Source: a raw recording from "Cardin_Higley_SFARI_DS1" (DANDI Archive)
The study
MeCP2 regulates gene expression; its loss causes Rett syndrome and its excess MECP2 duplication syndrome. Widefield calcium imaging of neocortex in awake, head-fixed mice was collected to compare large-scale activity in control, CRISPR MeCP2 knock-down and overexpression animals.

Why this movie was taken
One recording of many, not chosen for its content; female control mouse 106. Dorsal neocortex, both hemispheres, from above; possibly rotated or mirrored. GCaMP (470 nm excitation) brightens with pooled neural activity; each pixel pools many cells. The authors corrected for blood flow, but changes along the midline and rear veins are likely residual blood signal; mottling is noise. Left: fluorescence, fixed contrast. Right: dF/F against each pixel's clip mean, smoothed, black -2.8% to white +2.6%; mid-grey is near the mean, not zero activity. 200 frames, 0 to 59.7 s, 0.3 s apart, each averaging three 10 Hz frames, so faster events blur. Coarsely sampled, enlarged by interpolation; motion and bleaching uncorrected. Scale unknown. No stimulus listed. Wheel speed (2 s means) was 2 to 66 cm/s, lowest at 0-2, 10-12 and 42-44 s, highest at 14-16 and 50-52 s; face movement was 19 to 37 on a 0-100 session scale.

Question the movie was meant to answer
Does fluorescence across the dorsal cortex change during this minute, where and when, and does any change accompany running or face movement?

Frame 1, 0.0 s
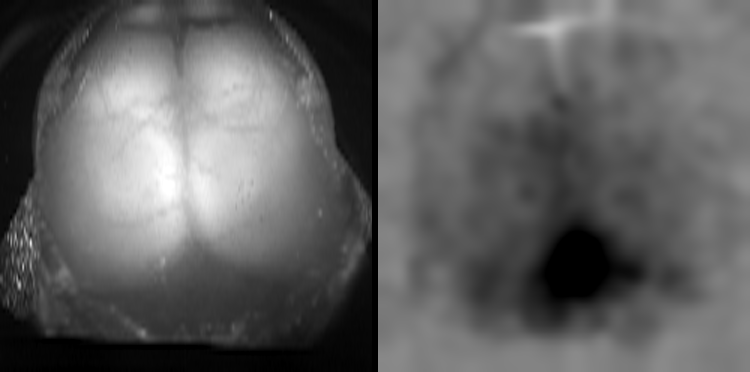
The dorsal neocortex of an awake mouse lies under the camera, its two hemispheres divided by the midline, where the superior sagittal sinus runs. The narrow end is probably frontal, with the olfactory bulbs just beyond it, and the broad, dim end probably lies over the rear veins and midbrain or cerebellum. When cortical neurons fire, calcium enters them and GCaMP brightens, so each point reports the pooled activity of many cell bodies and processes. Thalamic input, callosal links between hemispheres and arousal-related neuromodulators such as acetylcholine and noradrenaline normally coordinate these areas, and in other mice running and facial movement often accompany broad cortical activation. This control recording asks whether that happens here, as a reference for animals with altered MeCP2.

At the start, both hemispheres sit slightly below their average for the minute, with no area standing out as active, while the mouse is in one of its slowest running periods. That would fit lower arousal, but one frame cannot show a link. The strongest deficit lies at the rear midline, around the likely confluence of the venous sinuses, so residual blood signal explains it better than silenced neurons; the bright frontal midline streak is probably vascular or movement-related too. The brighter medial cortex in raw fluorescence likely reflects indicator level and illumination, not firing.

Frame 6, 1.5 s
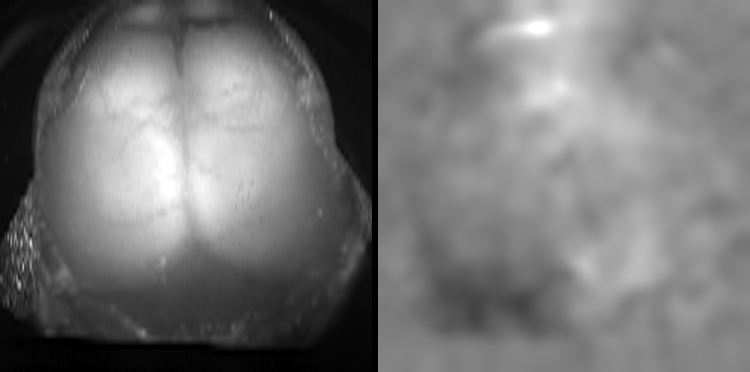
The cortex swings from a shared low to slightly above its average in about half a second. Between 0.3 and 0.9 s, GCaMP falls further in a band across the middle of both hemispheres, probably motor and limb somatosensory cortex, reaching nearly 2% below its mean. This near mirror-image dip suggests that shared thalamic drive or callosal coupling quieted both sides together. It has about half lifted by 1.2 s, and by 1.5 s much of the cortex is brighter, most clearly in medial frontal areas and the rear of one hemisphere, while the rear edge on the opposite side stays low. The recovery probably reflects neurons resuming firing together, as when arousal rises or movement starts, but the 2 s wheel averages, still low here, cannot show that.

The rear-midline deficit changes differently at first: its compact core breaks up at 0.6 to 0.9 s, just as the central band deepens, and dimming spreads along the rear edge. That supports a separate, vascular source there. The core then clears at 1.2 s, in the same step as the band begins to lift, so residual blood signal could contribute to the recovery as well.

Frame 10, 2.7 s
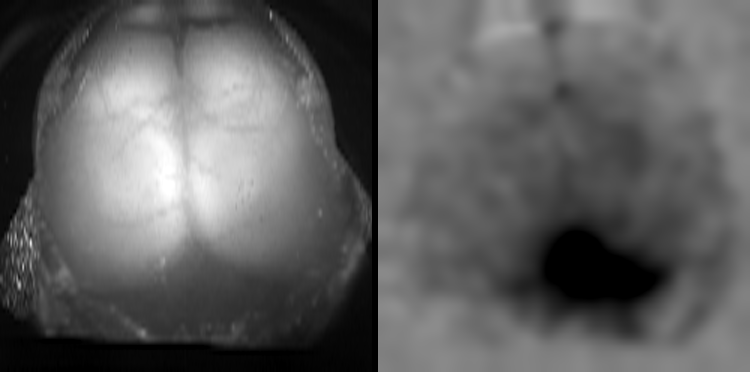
The brief shared rise in cortical activity ends. Both hemispheres stay slightly above their mean until about 2.1 s, then GCaMP falls below it nearly everywhere by 2.4 s and remains low at 2.7 s. A drop this broad and bilateral could mean that neurons lost a common drive, such as thalamic or neuromodulatory input.

Blood offers a competing explanation. The rear-midline deficit returns first, as a small spot at 1.8 s that deepens at 2.1 s, then expands abruptly by 2.4 s and spreads along the rear edge of one hemisphere. That course fits the sinus confluence and one transverse sinus filling with blood, where haemoglobin absorbs light, better than one-sided silencing of visual or retrosplenial cortex. A thin dark arc across frontal cortex at 2.4 s also looks like a vein or slight brain movement. Because the cortical fall coincides with the sinus expansion, some of it is probably vascular. The slowest wheel period ends at 2 s, so faster running may contribute, but the averages cannot time its onset.

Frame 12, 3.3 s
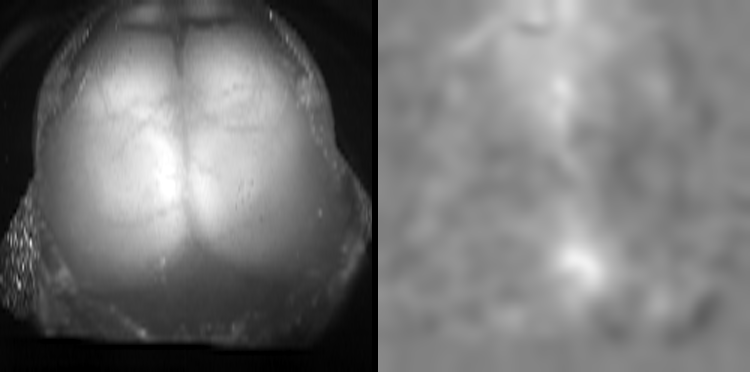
The broad cortical dip lifts as abruptly as it began. By 3.0 s GCaMP in both hemispheres is back close to its mean, and it stays there at 3.3 s, slightly lower in the middle of one hemisphere. Neurons may have regained a shared drive, but the rear-midline deficit collapses in the same 0.3 s step, leaving only faint patches. This matched timing strengthens the case that much of the dip was not neuronal.

By 3.3 s the probable sinus confluence has overshot to well above its mean, and a streak brightens along the frontal midline. Signal following the superior sagittal sinus at both ends fits less blood absorbing light there, or a small shift of the brain beneath the skull. The reversal is faster than the usual seconds-long blood-flow response to neural activity, so a pressure change or movement is more likely; in other mice, abdominal contraction around locomotion shifts the brain. The faint frontal brightening beside the streak may share that origin.

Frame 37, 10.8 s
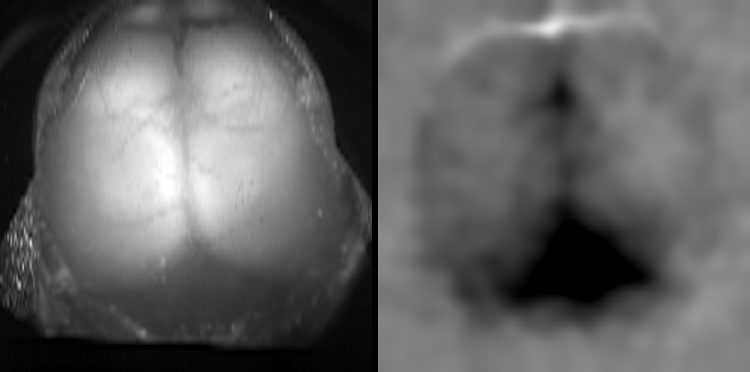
Neurons across both hemispheres probably share a brief strong rise, and the venous drainage then swings repeatedly until the mouse slows. From 3.6 to 4.2 s GCaMP brightens over nearly the whole cortex, to about 1.4% above its mean, with the probable sinus confluence and a long stretch of the superior sagittal sinus brightening at least as much. The mouse has begun running faster, so arousal or locomotor drive fits, but a peak centred on the sinuses suggests that reduced blood absorption supplies much of it. In other mice, running onset quickly lowers haemoglobin in the large veins draining to the sagittal sinus and in dural veins [PMC11931294].

Cortex dips to 0.5% below its mean at 5.1 s and is modestly above it from 6.6 to 8.1 s during sustained running. The confluence is bright for most of 5.4 to 8.1 s, darkens briefly at 8.7 s and brightens again by 9.3 s, so cortex and sinus only partly move together.

The confluence darkens at 9.9 s and again, much more widely, by 10.8 s, slightly exceeding the deficit at 2.7 s. The deficit extends forward along the superior sagittal sinus, and cortex falls to about 0.9% below its mean. The mouse is again running slowly, at 5 cm/s on average, as at the start. Slowing probably lets the sinuses refill, as intracranial pressure falls or the veins relax. Lower arousal could also quiet the cortex, but this frame cannot separate it from blood or movement.

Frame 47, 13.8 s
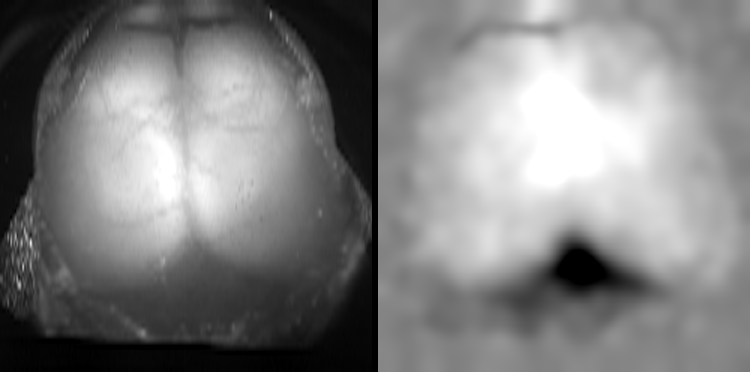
Neurons across both hemispheres probably switch together from a sustained low to the strongest cortical activation so far. The cortex stays about 1% below its mean for nearly 3 s, from 10.8 to 13.2 s. The dip is deeper in paired patches beside the midline, probably in motor and limb somatosensory areas, and lateral cortex is less affected. Wheel speed averages only 5 cm/s at 10 to 12 s and 16 cm/s at 12 to 14 s, so reduced movement-related firing fits. The sagittal sinus and probable confluence stay dark throughout, which supports the link between slow running and sinus filling and means that absorption probably deepens the dip.

The low then ends within 0.6 s. GCaMP climbs to slightly above its mean at 13.5 s and to about 1.7% above it at 13.8 s, most in medial frontal and central cortex. The fastest running period begins at 14 s, so an arousal or locomotor drive through thalamus and neuromodulators fits, though 2 s averages cannot time running onset.

Unlike at 3.6 s, the cortex brightens while the confluence stays dark, which favours neural activity. However, the frontal superior sagittal sinus flips from deeply dark to bright, so emptying veins probably add to the midline peak. In other mice, even calcium-insensitive GFP shows a widefield response at running onset [PMC12119086], so this rise cannot be read as firing alone.

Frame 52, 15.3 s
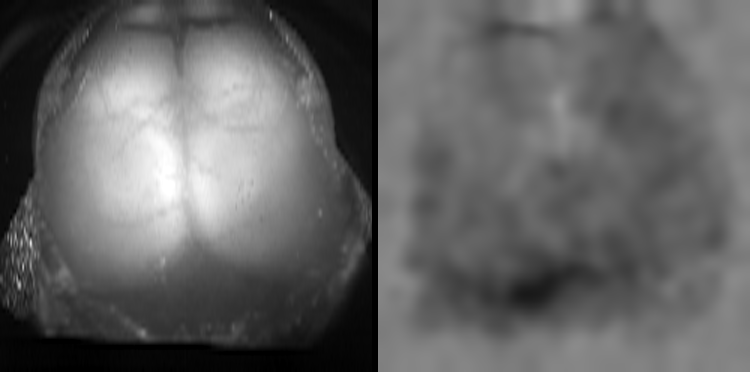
The shared cortical activation fades to its mean within about a second, although the 2 s average places this in the fastest running period. GCaMP brightness retreats from lateral and rear cortex toward the midline by 14.1 s. Most of both hemispheres are near their mean by 14.7 s, and they fall modestly below it by 15.3 s. Neurons probably fired in a brief common burst and then lost that drive, with the fade partly reflecting calcium clearance and GCaMP's slow release of calcium. A transient at a change in locomotion or arousal would fit. Because the dip comes late in the period, the average cannot show whether the mouse was still running fast, so activity that follows speed more closely is not excluded.

The frontal midline streak outlasts the broader cortical signal, supporting a separate contribution from the superior sagittal sinus. Meanwhile the probable sinus confluence recovers from 14.4 s, leaving a weaker deficit toward one transverse sinus. Cortex therefore dims while the confluence brightens, so they do not share one simple blood signal. The late dip could be reduced firing, or delayed blood inflow after the burst, which absorbs light if incompletely corrected.

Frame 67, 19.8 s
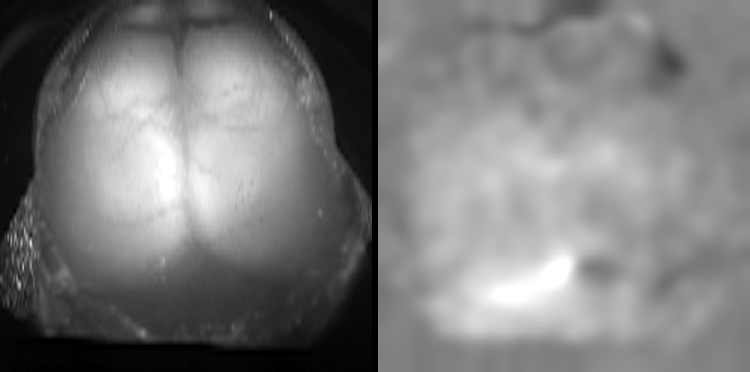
Neurons across the cortex stay mostly quiet, then probably become active together again near the end. The dip after the burst deepens to about 1% below the mean at 16.5 s in both hemispheres and lifts to about the mean by 17.4 s. Its later part falls after 16 s, when the wheel average drops from 66 to 24 cm/s, so reduced locomotor drive fits as well as delayed blood inflow. A second dip of similar depth follows at 17.7 to 18.0 s, but the probable confluence and the frontal superior sagittal sinus turn deeply dark with it, so sinus filling probably supplies more of that one.

At 18.9 to 19.2 s GCaMP brightens modestly, most over medial frontal and central cortex. By 19.8 s the frontal part has faded while central and rear areas of both hemispheres are brighter, which could be activity shifting backward.

The veins repeat a sequence, however: the frontal superior sagittal sinus turns from dark at 18.3 s to bright at 19.2 s while the confluence is deeply dark, as around 13.8 s. The confluence and one transverse sinus then flip to very bright, so the rear brightening is least trustworthy. This repetition weakens my earlier argument that a dark confluence favours a neuronal origin.

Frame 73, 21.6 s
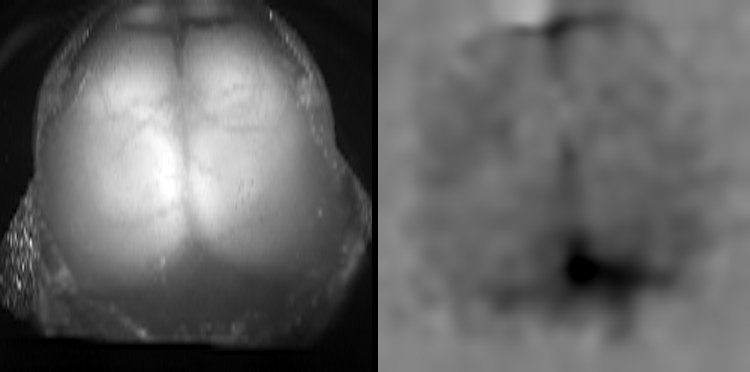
Neurons across both hemispheres probably complete another brief shared activation, then quiet together. GCaMP brightens over nearly the whole dorsal cortex by 20.4 s, frontal areas included, fades by 20.7 s and drops below its mean from 21.0 s. Because frontal cortex brightens again, the backward shift I suggested at 19.8 s now looks unlikely.

The veins help separate the causes. At 20.4 s the probable sinus confluence shows only a small bright spot, and through 21.3 s only a weak deficit, while the cortex is already clearly low. The deep refilling of the confluence, its transverse branch and part of the superior sagittal sinus appears at 21.6 s, without a matching further cortical fall. Sinus filling therefore cannot have started this dip; lost common drive, GCaMP decay or delayed blood inflow within cortex remain possible.

The one-sided brightening at 20.1 s is gone within 0.3 s and accompanies a dark confluence, sagittal sinus and frontal border, stronger toward the dimmer hemisphere at the rear. Blood absorption on that side, or a tilt of the brain, is a safer explanation than one hemisphere firing alone; any in-plane shift is too small to produce it.

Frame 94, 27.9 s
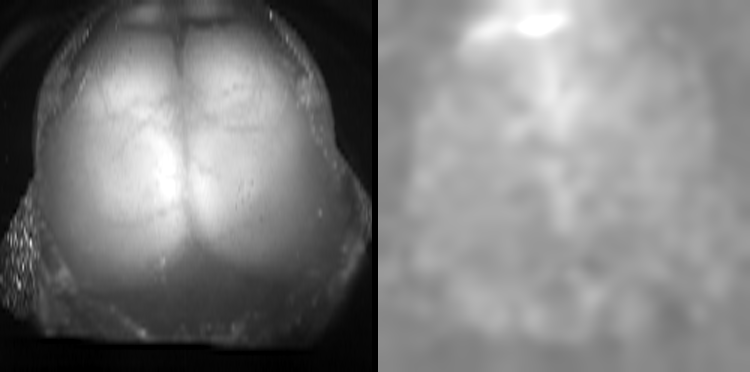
Neurons across both hemispheres probably rise and fall together repeatedly, rather than firing in one isolated burst. GCaMP lies modestly above its mean over most of the cortex at 22.8 s, falls below it at 23.7 s and to about 1.1% below it at 24.0 s, then swings back above it from 24.3 to 25.2 s. It is near or slightly below its mean from 25.8 to 27.3 s, and about 1% above it at 27.9 s. Thalamic or neuromodulatory drive could coordinate such swings. Wheel speed averages 16 to 32 cm/s here, so extreme running speed is not required for them.

The dip at 23.7 s begins while the probable sinus confluence shows no deficit, so sinus filling did not start it. By its deepest point at 24.0 s, however, the confluence and the superior sagittal sinus are deeply dark, and both clear in the same 0.3 s as the cortex recovers. The start could be reduced firing, but the deepest part is probably largely blood absorption. The confluence darkens again by 25.5 s, deepens by 27.0 s and clears by 27.9 s as the cortex brightens. The strong frontal-border and midline peaks at 27.9 s look like movement or venous signal, so only the weaker, widespread rise is plausibly neuronal.

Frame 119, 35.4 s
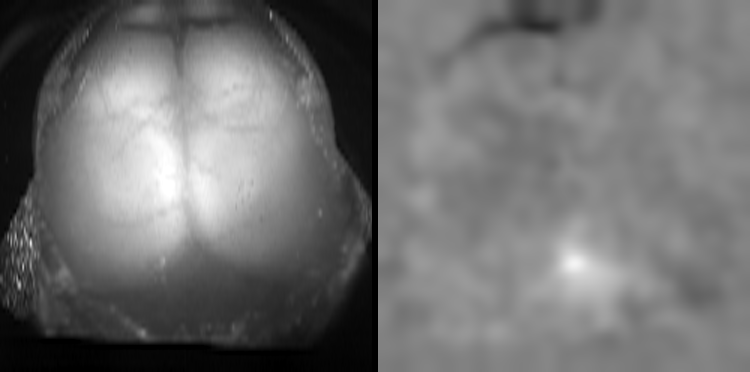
Neurons across both hemispheres probably keep rising and falling together, while the venous drainage settles into a longer-lasting bright state as the mouse runs steadily, at 33 to 48 cm/s from 28 s. GCaMP peaks about 1.1% above its mean at 28.2 s, is near it at 29.1 s and above it again at 30.3 s.

At 30.6 to 30.9 s the probable confluence and the superior sagittal sinus flip to deeply dark. Paired patches of central cortex nevertheless stay above their surroundings on both sides of the midline, probably motor and limb somatosensory areas. Blood spreading from the midline would dim them, so bilateral firing there is more plausible than in most swings here.

From 31.2 s the confluence is bright at every moment. Lower blood volume there would fit: in other mice most dural vessels constrict during running [PMC4181491]. Frontal and central cortex dips to about 0.7% below its mean at 32.1 s, then rises to about 1.1% above it at 33.9 s, more in one hemisphere, and returns to its mean by 35.1 s. Since cortex moves both ways meanwhile, confluence brightness cannot explain these swings.

The frontal border is bright during the 30.3 s rise and dark at 32.1 s, so brain movement may contribute, but it stays near its mean during the 33.9 s rise.

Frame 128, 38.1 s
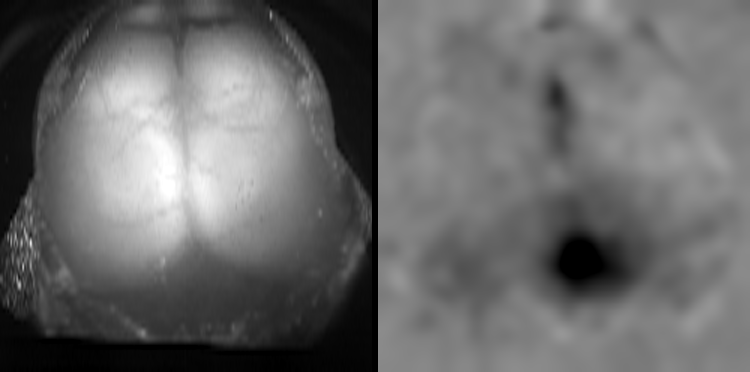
The venous drainage flips abruptly after seconds of brightness, while neurons across the cortex show only a weak shared dip. The probable sinus confluence stays bright through 37.8 s, fluctuating in strength, with brightness extending along both rear margins as expected for paired transverse sinuses. By 38.1 s it is deeply dark, as it was briefly at 30.9 s, and the frontal superior sagittal sinus darkens with it. A reversal within 0.3 s along connected sinuses fits rapid blood refilling, perhaps after a pressure or posture change, far better than silenced neurons.

Frontal and central cortex dips by about half a percent in both hemispheres at 36.6 to 36.9 s and returns close to its mean by 37.8 s. The confluence is bright during that dip, so sinus filling cannot explain it; reduced common drive could, but the dark frontal border again allows brain movement. At 38.1 s much frontal and lateral cortex holds near its mean, so the dark halo over rear medial cortex is probably blood absorption spreading from the confluence, not a cortex-wide loss of firing.

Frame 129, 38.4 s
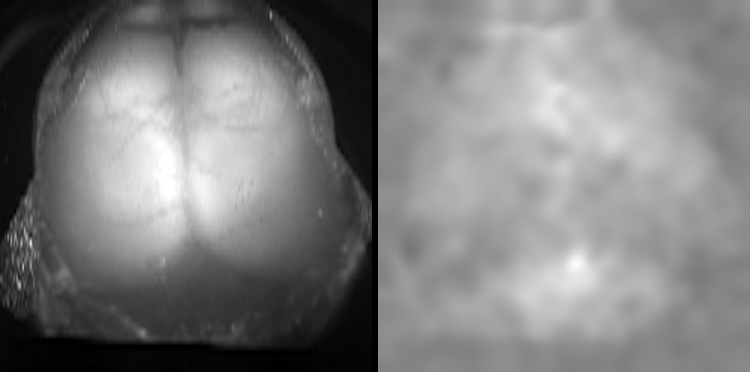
The venous drainage empties again within 0.3 s. The probable sinus confluence flips from deeply dark to well above its mean, and the frontal superior sagittal sinus reverses with it. With the confluence bright at 37.8 s too, the darkening at 38.1 s was a brief interruption. A refill and clearance this short fits a transient pressure pulse or a small brain movement, for instance from abdominal contraction during locomotion, better than the slower blood-flow response to neural activity.

The dark halo over rear medial cortex vanishes in the same step, which supports blood absorption or movement there rather than silenced neurons. GCaMP also rises in both hemispheres, by more than 1% in one step to about 1% above its mean, mostly in medial frontal and central areas. The wheel average is high, at 56 cm/s, so neurons may be sharing a locomotor or arousal drive, but because the rise coincides with the sinus reversal and peaks along the frontal midline, part of it is probably vascular.

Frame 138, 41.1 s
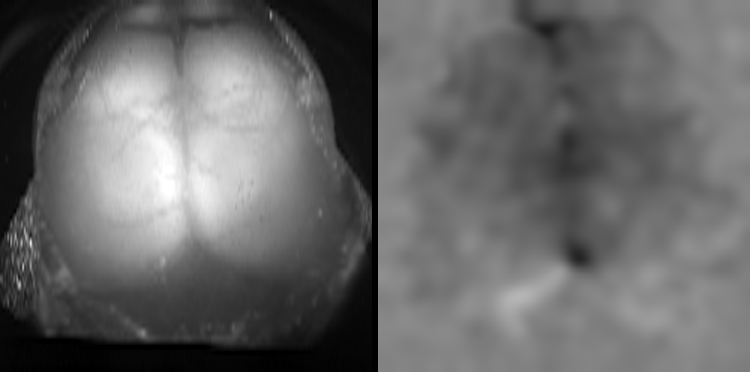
The shared cortical rise outlasts the sinus reversal only briefly, and the cortex later dims abruptly together with the midline veins. GCaMP stays about 1% above its mean to 38.7 s, fades by 39.6 s and remains close to its mean until 40.8 s. The probable sinus confluence is strongly bright from 38.7 to 40.8 s, so low blood absorption in the rear sinuses does not brighten the whole cortex.

Frontal cortex is slightly low by 40.8 s. By 41.1 s the dip spans frontal and central areas of both hemispheres, while the confluence and much of the superior sagittal sinus darken and one transverse sinus stays bright. Neurons may have lost a common drive, but a fall within 0.3 s that is deepest along the midline, with the frontal border darkening too, suggests that venous refilling or brain movement contributes much of it. The dip precedes the slowest period, listed from 42 s, but wheel speed already averages 21 cm/s from 40 s, down from 56 cm/s in the previous 2 s. Slowing could therefore accompany its onset.

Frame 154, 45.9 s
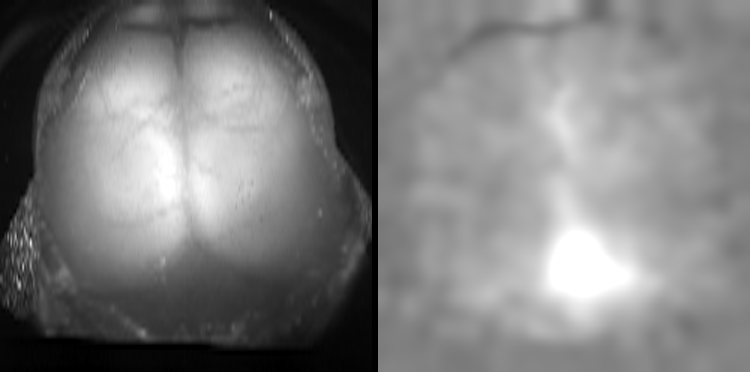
The midline veins fill deeply and then empty while the mouse is running slowly, and neurons across both hemispheres probably quiet and then rebound together. The dip persists at about 0.7% below the mean through 42.0 s. By 42.6 s cortex is 1.7% low, and the frontal superior sagittal sinus and probable confluence are far below their means and still low at 43.5 s. Paired dips of about 2% flank the midline in probable motor and limb somatosensory cortex, as in the earlier slow periods, while lateral cortex falls much less. Reduced movement-related firing would fit, but blood absorption spreading from the sinus would too. All three slowest periods now include dark sinuses and these paired dips, which strengthens the link with slow running, though filling also occurs at other times.

The low ends in a single step: by 43.8 s GCaMP is 0.7% above its mean, a gain of 2% in 0.3 s. This resembles 13.8 s and fits renewed arousal or locomotor drive, with wheel speed averaging 58 cm/s from 44 s. However, the sagittal sinus reverses in the same step, so much of so fast a change is probably venous emptying. Cortex stays modestly high, easing to 0.3% at 45.3 s and returning to 0.8% by 45.9 s, while the confluence is slightly dark at 44.4 s and very bright from 45.0 s. Confluence emptying alone therefore does not set cortical brightness.

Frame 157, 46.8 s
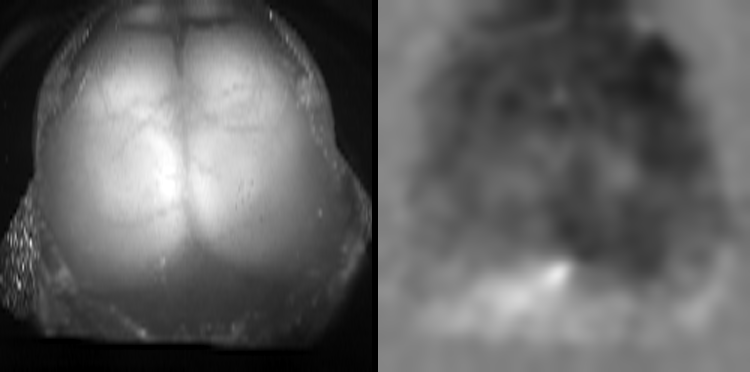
Both hemispheres dim together, probably through lost common neuronal drive combined with blood or movement. GCaMP sits slightly above its mean at 46.2 s, slips just below it in frontal and lateral cortex by 46.5 s, then falls far lower across almost the whole dorsal cortex by 46.8 s. Unlike the dips at 38.1 and 41.1 s, this one is not centred on the midline veins: it is deepest in the frontal and lateral cortex of one hemisphere.

The probable sinus confluence shrinks from 45.9 s, yet a bright remnant and one transverse sinus stay above their means at 46.8 s. Sinus filling therefore cannot explain the dip, and a uniform loss of excitation light is unlikely. However, most of the fall takes 0.3 s, fast for GCaMP to release calcium, and the olfactory bulb region darkens too. A brain tilt or blood entering cortical vessels could explain the speed and asymmetry. No listed running extreme coincides.

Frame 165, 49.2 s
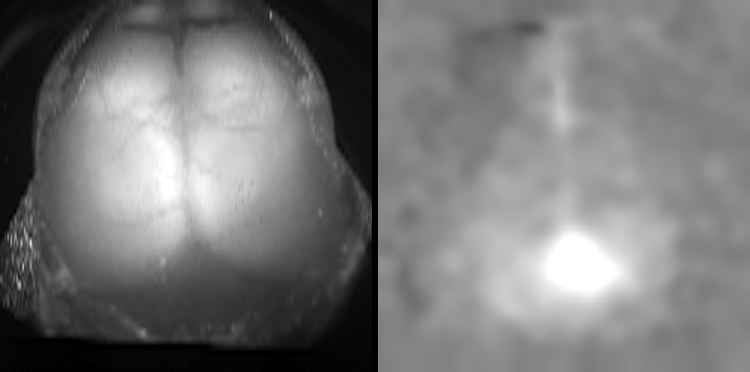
The venous drainage fills and empties twice, and blood or brain movement probably accounts for most of the accompanying cortical dips. At 47.1 s the superior sagittal sinus, probable confluence and surrounding frontal and rear medial cortex reach the deepest deficit so far, stronger in one hemisphere. I treated the 46.8 s dip as separate from sinus filling, but it now looks like the leading edge of this vascular or movement event.

By 47.7 s GCaMP is back near or slightly above its mean, too rapid and complete a reversal for widespread silencing to be the simplest cause. A small confluence deficit remains, grows at 48.0 s, and accompanies a second, more symmetrical dip at 48.3 s, so some shared loss of neuronal drive remains possible. Cortex recovers by 48.9 s, before the confluence brightens strongly at 49.2 s. The bright halo over rear medial cortex is therefore probably reduced blood absorption, not visual or retrosplenial firing. The fastest running period listed from 50 s has not begun.

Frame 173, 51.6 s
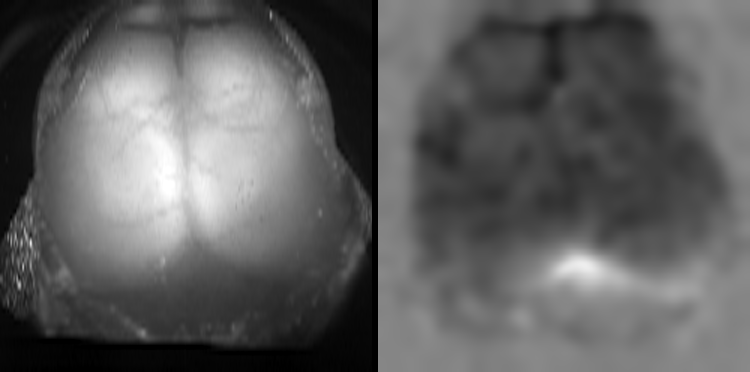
Both hemispheres dim deeply near the end of the fastest listed running period, so brief cortical changes do not simply mirror the 2 s running average. GCaMP rises modestly above its mean from 50.1 to 50.7 s, as that period begins, then falls below it by 51.3 s and to about 1.3% below it across almost the whole dorsal cortex by 51.6 s. This resembles the rise and dip around 13.8 to 15.3 s, so neurons may briefly share an arousal or locomotor drive and then lose it. In both cases the dip comes late in the fast period, so the mouse may already have been slowing; the average cannot show that.

The probable confluence stays bright throughout, so its filling cannot cause the dip. Blood within cortex could: at 51.6 s the frontal sagittal sinus and a branch crossing one hemisphere's frontal cortex are darkest, like a draining vein. In other mice, running raises blood volume in limb somatosensory cortex but not in frontal cortex [PMC6893036], so a dip that is just as deep frontally does not match the usual running response. The dark frontal border keeps brain movement possible too. The dip is therefore weak evidence for silencing.

